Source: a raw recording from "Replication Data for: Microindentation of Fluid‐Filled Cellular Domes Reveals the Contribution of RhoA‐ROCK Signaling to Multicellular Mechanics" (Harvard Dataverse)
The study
The authors indent fluid-filled domes, places where a cultured cell monolayer lifts off the dish, with a micro-tensiometer to probe how RhoA-ROCK signalling relates to multicellular mechanics. The deposit does not state cell type or species; a lab sheet suggests iPSC-derived choroid-plexus-like epithelium (inferred).

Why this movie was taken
It belongs to a permeability assay with 4 kDa dextran, in which the same nine fields were each recorded twice at '0hr' and twice at '2hr' of Rho activation, with no untreated time-matched control. This is field 4, first of its four recordings, before Rho activation. Live monolayer, top view. Grey is 488 nm-excited fluorescence, inferred to be the dextran; darker areas then have less dye in the optical section. There is no recorded cell label, domes are not annotated, and the bright specks are unidentified. Single confocal plane, 4x/0.2 NA, 3.04 µm/pixel, field 3.1 mm wide; 8 frames, 78 s apart, 0 to 547 s by file timestamps. The time of dextran addition is not recorded, and no stimulus is recorded during the movie. Contrast is fixed within the movie, with the brightest specks clipped; brightness cannot be compared between movies.

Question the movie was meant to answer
Before Rho activation, how is the dye signal distributed across the monolayer, and does it change over about 9 minutes?

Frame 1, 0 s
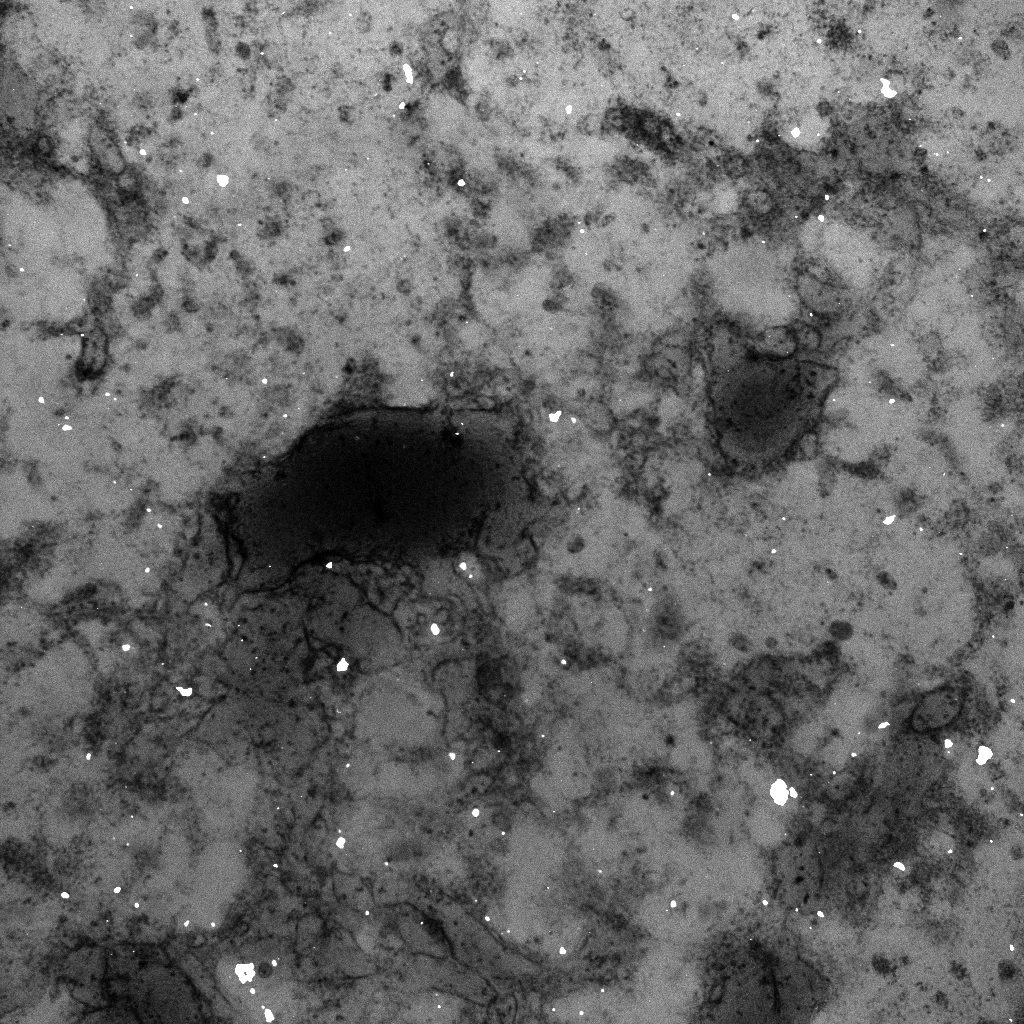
The system is a living epithelial sheet, probably choroid-plexus-like, that separates the medium above it from the dish below. In dome-forming epithelia generally, cells pump ions across the sheet, water follows, and tight junctions stop the fluid leaking back, so pressure lifts poorly attached patches into domes. Small dextran of 4 kDa crosses such a sheet mainly between cells, so its entry into a sealed space reports junctional leak. RhoA-ROCK drives actomyosin contraction, which tensions junctions and could change that leak; this recording is the baseline before activation.

At this moment the dye is very uneven. Much of the field holds fairly uniform signal, but one compartment nearly 1 mm long largely excludes it, as does a smaller one about 0.4 mm across, with further dim zones at the lower edge. Fluid-filled domes with intact junctions would look like this, the fluid displacing dyed medium, though thick or piled-up tissue could too. Thin dark strands along the margins of the large compartment may be folded sheet or cell ridges. Mottled dark patches elsewhere probably mark cells rising into the optical section, which is thick at this low aperture. One frame shows exclusion, but not whether dye is entering.

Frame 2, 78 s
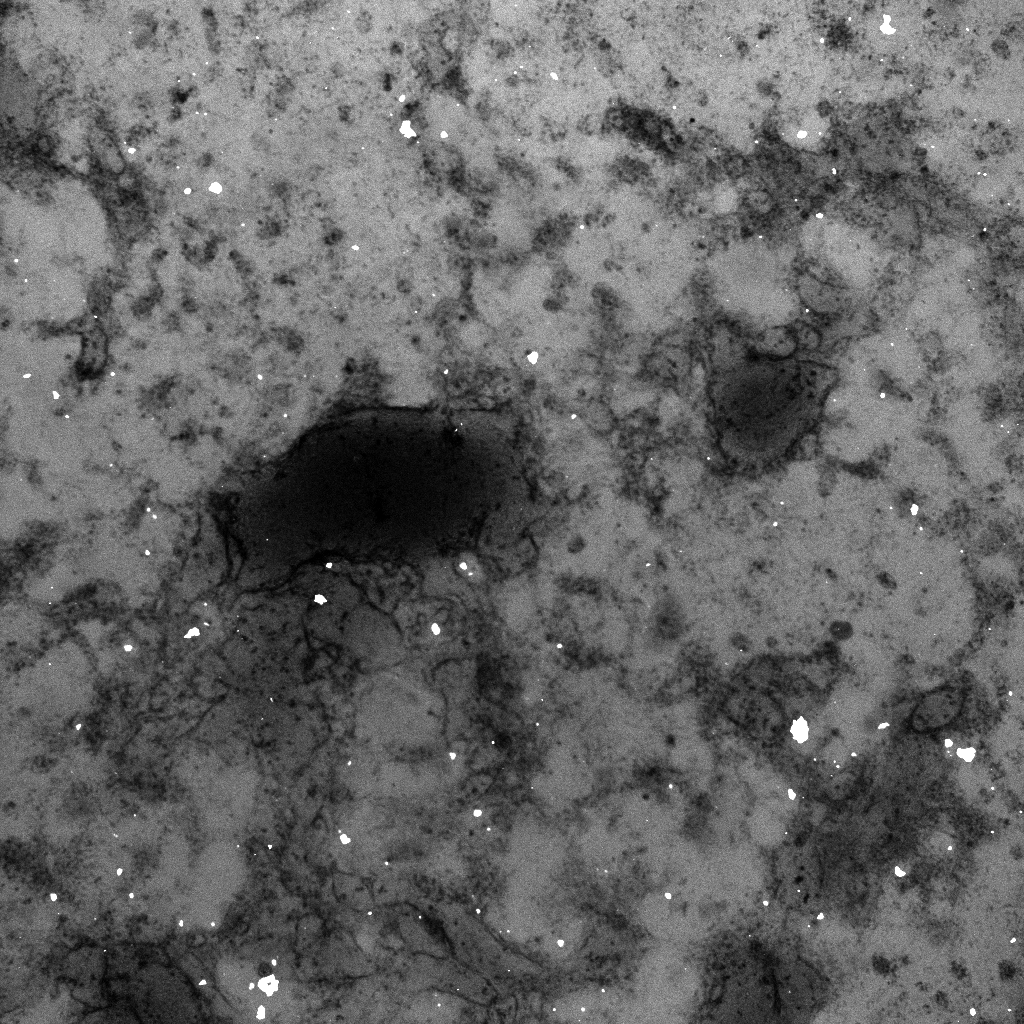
The sheet holds its barrier over this interval: the large and small dye-excluding compartments keep their outlines and depth of exclusion, and the strands along their margins stay put. A 4 kDa dextran diffuses freely by roughly 150 µm in 78 s (estimated from its size), so dye open to these compartments should have begun to blur their edges. Their persistence favours something holding dye out, such as a sealed epithelium over fluid, but solid tissue would look just as stable, and a slow leak could be too small to see yet.

What does move is the specks. Several large ones shift by nearly 200 µm, about 2.5 µm/s, far faster than epithelial cells crawl, and not all in the same direction. They are probably loose debris or dye aggregates carried by currents in the medium. Other specks, including some beside the large compartment, stay fixed and are probably stuck to the sheet, which itself shows no visible contraction or dome collapse.

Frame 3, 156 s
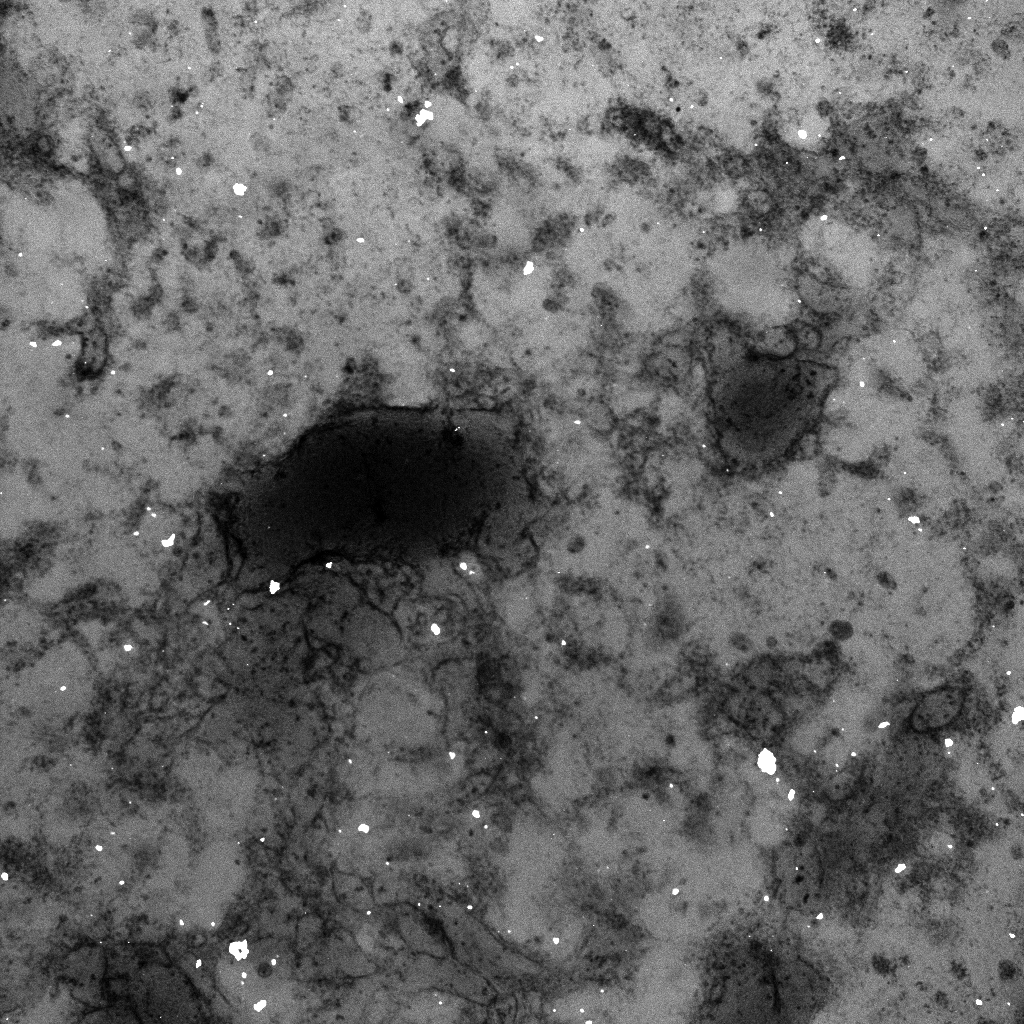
The sheet again shows no visible change: both dye-excluding compartments keep their outlines and depth, and the marginal strands and the mottled cell patches stay in place. That strengthens the case for a standing barrier. By 156 s, free 4 kDa dextran should diffuse about 200 µm, roughly the half-width of the smaller compartment, so an open pocket of fluid there should have begun to fill visibly. Tight junctions over dome fluid would explain the exclusion, but so would solid tissue, and a slow leak could still be hidden.

The loose specks keep drifting by up to about 290 µm. Two large ones roughly half a millimetre apart head in nearly opposite directions, and one passes along the strands below the large compartment. With the tissue itself fixed, this fits particles floating above the cells in local currents, not stage drift or cell migration. Such stirring probably also keeps dye above the sheet mixed, making stagnant, dye-poor medium a less likely cause of the dark compartments.

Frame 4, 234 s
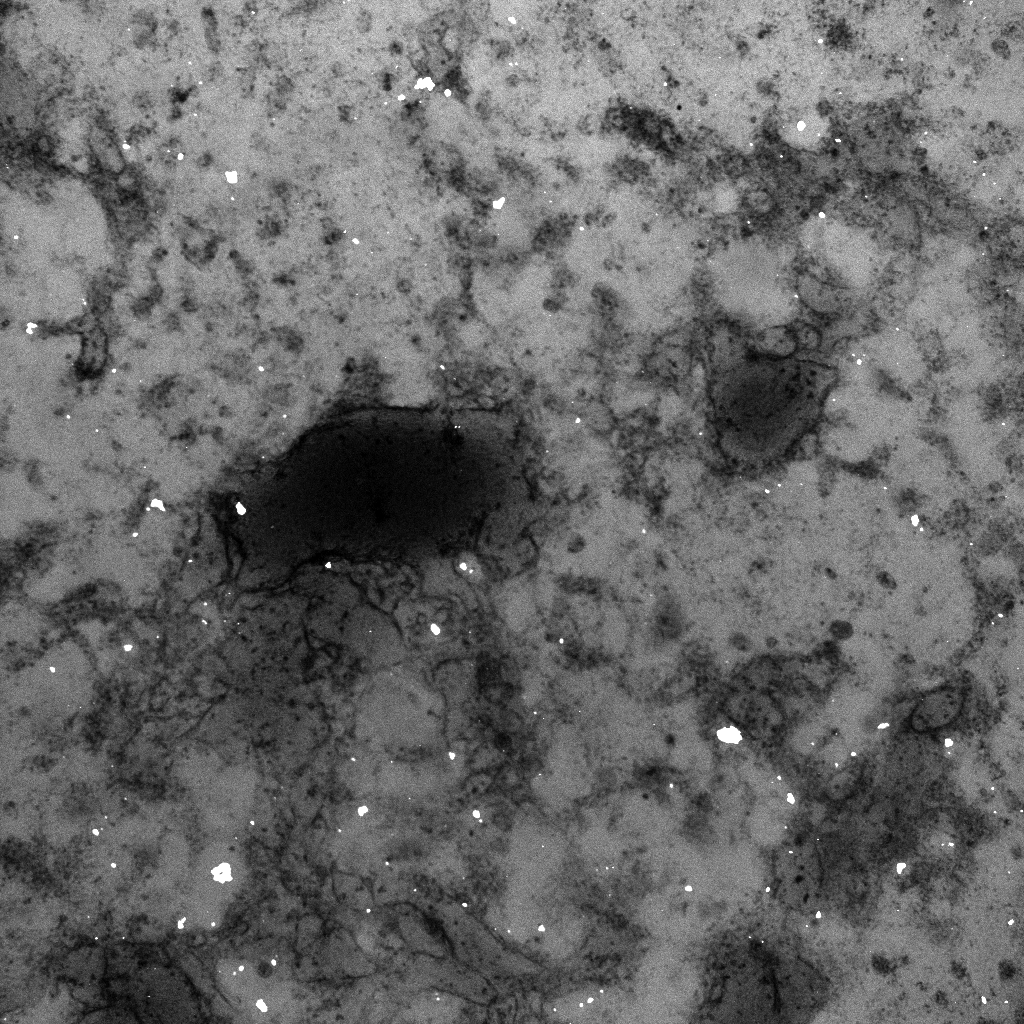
The sheet keeps its barrier, with no visible filling or dome movement. By 234 s, free 4 kDa dextran should diffuse about 250 µm, roughly half the width of the large compartment, so an open fluid pocket of that size should be brightening well inward, yet its core stays as dark as before. The compartment's exclusion is graded, with a crisp edge along one marginal strand and a soft fade at one end. Because that fade has not advanced, it is probably the slope of the raised tissue passing through the thick optical section, rather than dye diffusing inward. A rounded dome fits well, though a solid mound would look the same and a slow leak remains possible.

Several large specks moved about 100–250 µm, now mostly in one general direction, while others, including some beside the large compartment, stayed put. Medium flow past adherent debris still explains this best, with no sign of cell movement.

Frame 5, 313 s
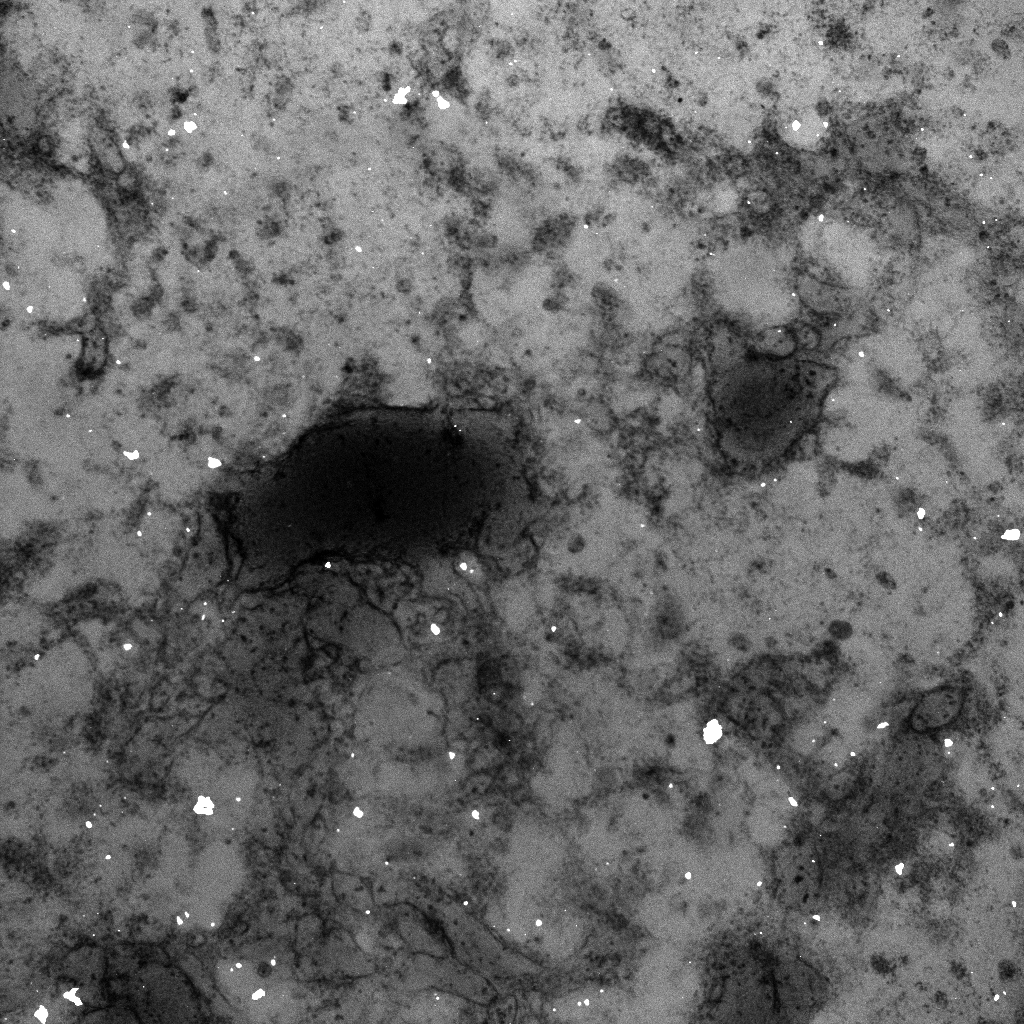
The sheet still shows no visible leak. Both dye-excluding compartments keep their depth and outline, and the strands bordering them have not shifted. Free 4 kDa dextran should by now diffuse roughly 290 µm, more than the large compartment's half-width across its short axis, so slow diffusion through open fluid no longer explains its dark core. The smaller compartment is consistently less dark. Since 0 s it has regained no more than about 2% of its missing signal, so it is probably a lower or narrower mound with more dyed medium in the optical section, rather than a dome caught filling, though earlier leakage that has levelled off would look similar. A sealed dome and solid tissue remain indistinguishable.

Two fairly large specks near the end of the large compartment, one of them over its dim edge, moved about 160–170 µm in parallel, while specks on its lower margin stayed fixed. The two largest loose specks differed, one going about 210 µm and the other only about 50 µm. Local currents in the medium probably carry the loose ones over tissue that is itself holding still.

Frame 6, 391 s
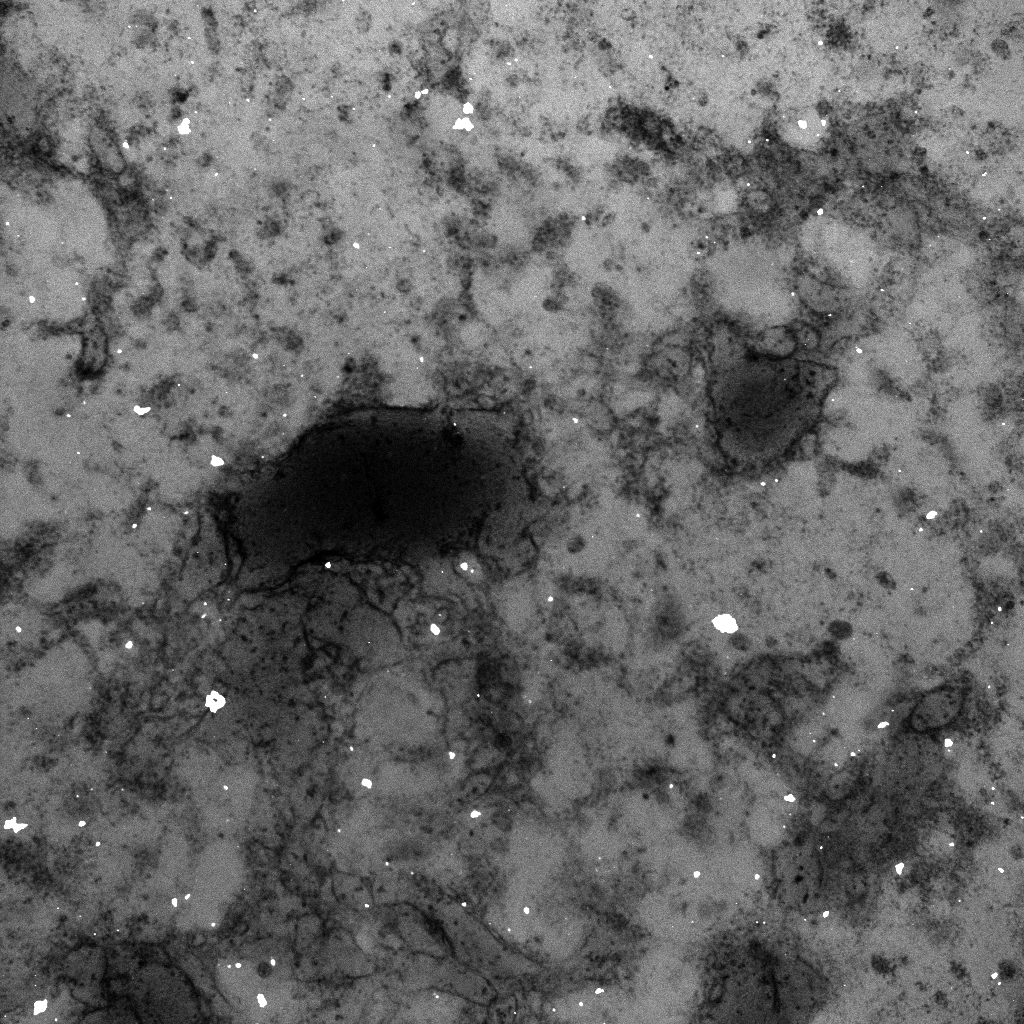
The epithelial sheet still holds steady. Both dye-excluding compartments keep their dark cores and outlines, and the strands and mottled cell patches have not moved, so there is still no visible leak. This adds time to the case for a standing barrier but cannot separate a sealed dome from solid tissue.

The medium above the sheet moves unevenly. Two of the largest specks, about 1.5 mm apart, travelled roughly 320–330 µm in nearly the same direction, about 4 µm/s, both faster than in the previous interval. One ended over the dim, strand-rich tissue below the large compartment without visibly disturbing it. Such matched movement points to a broad current rather than self-propelled particles. Yet two mid-sized specks that had been drifting came almost to rest, one just outside the end of the large compartment, and smaller loose ones went only about 90–140 µm. The slow ones perhaps lie nearer the cells, where flow is slower, or have caught on them. The current could be convection in the dish. Choroid plexus cilia are mostly non-motile, beating only transiently around birth [PMC4325912], and nothing here shows beating.

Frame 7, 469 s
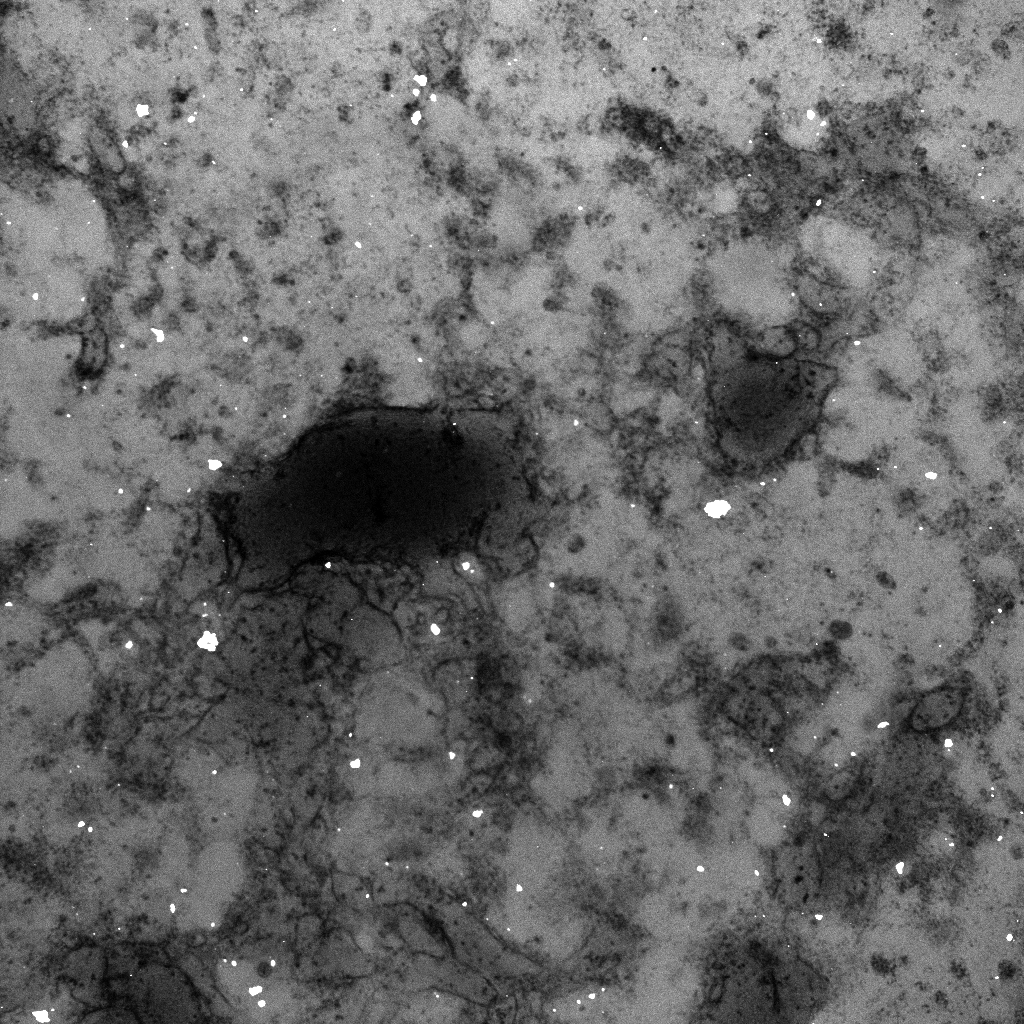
The epithelial sheet keeps excluding dye without visible change: both compartments hold their outlines and depth, and the soft fade at the end of the large one has not moved inward. By 469 s, free 4 kDa dextran should diffuse roughly 350 µm, so any leak must be slow on this timescale. The time of dextran addition is unknown, so the barrier could have been standing for longer, or a small leak could already have levelled off. A sealed dome and solid tissue still look alike.

The current above the sheet is uneven. The largest speck travelled about 350 µm toward the smaller compartment, while the one over the strand-rich tissue below the large compartment moved only about 180 µm in a similar direction, roughly half its previous pace. It probably lies closer to the cells or in the shelter of the raised tissue. The strands it left behind look undisturbed, supporting particles passing above the sheet rather than attached to it.

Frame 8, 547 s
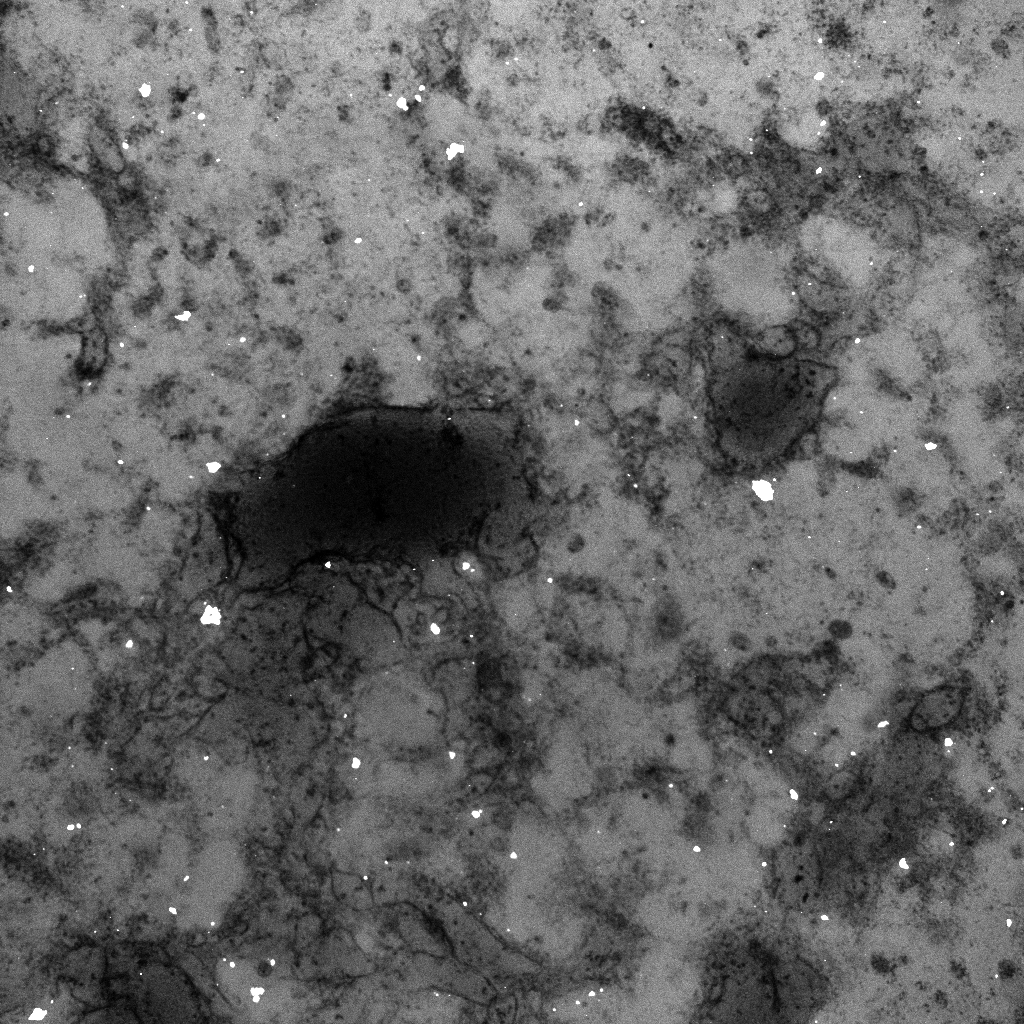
The epithelium ends the baseline much as it began, with no dye front entering: both compartments keep their outlines and dark cores, and the soft edge of the large one has not moved inward. Over 547 s, free 4 kDa dextran should diffuse roughly 380 µm, so a compartment open around its edge should have filled almost completely. Instead the large one has regained under 1% of its missing signal and the smaller one about 2%. These rises do not spread in from the edges, and dim tissue elsewhere brightens slightly too, so they are weak evidence of leak. Before Rho activation, then, the dye distribution is uneven but nearly steady. That fits tight junctions sealing dome fluid, but one plane cannot rule out solid tissue, and a slow leak or one already levelled off remains possible.

The current above the sheet has slackened. The largest speck moved about 150 µm, turning to lie just outside the smaller compartment's margin, and the one nearing the large compartment's end about 80 µm, each under half its previous step. The tissue beneath stays still, so these changes in pace probably reflect fluctuating flow in the medium rather than cell activity.

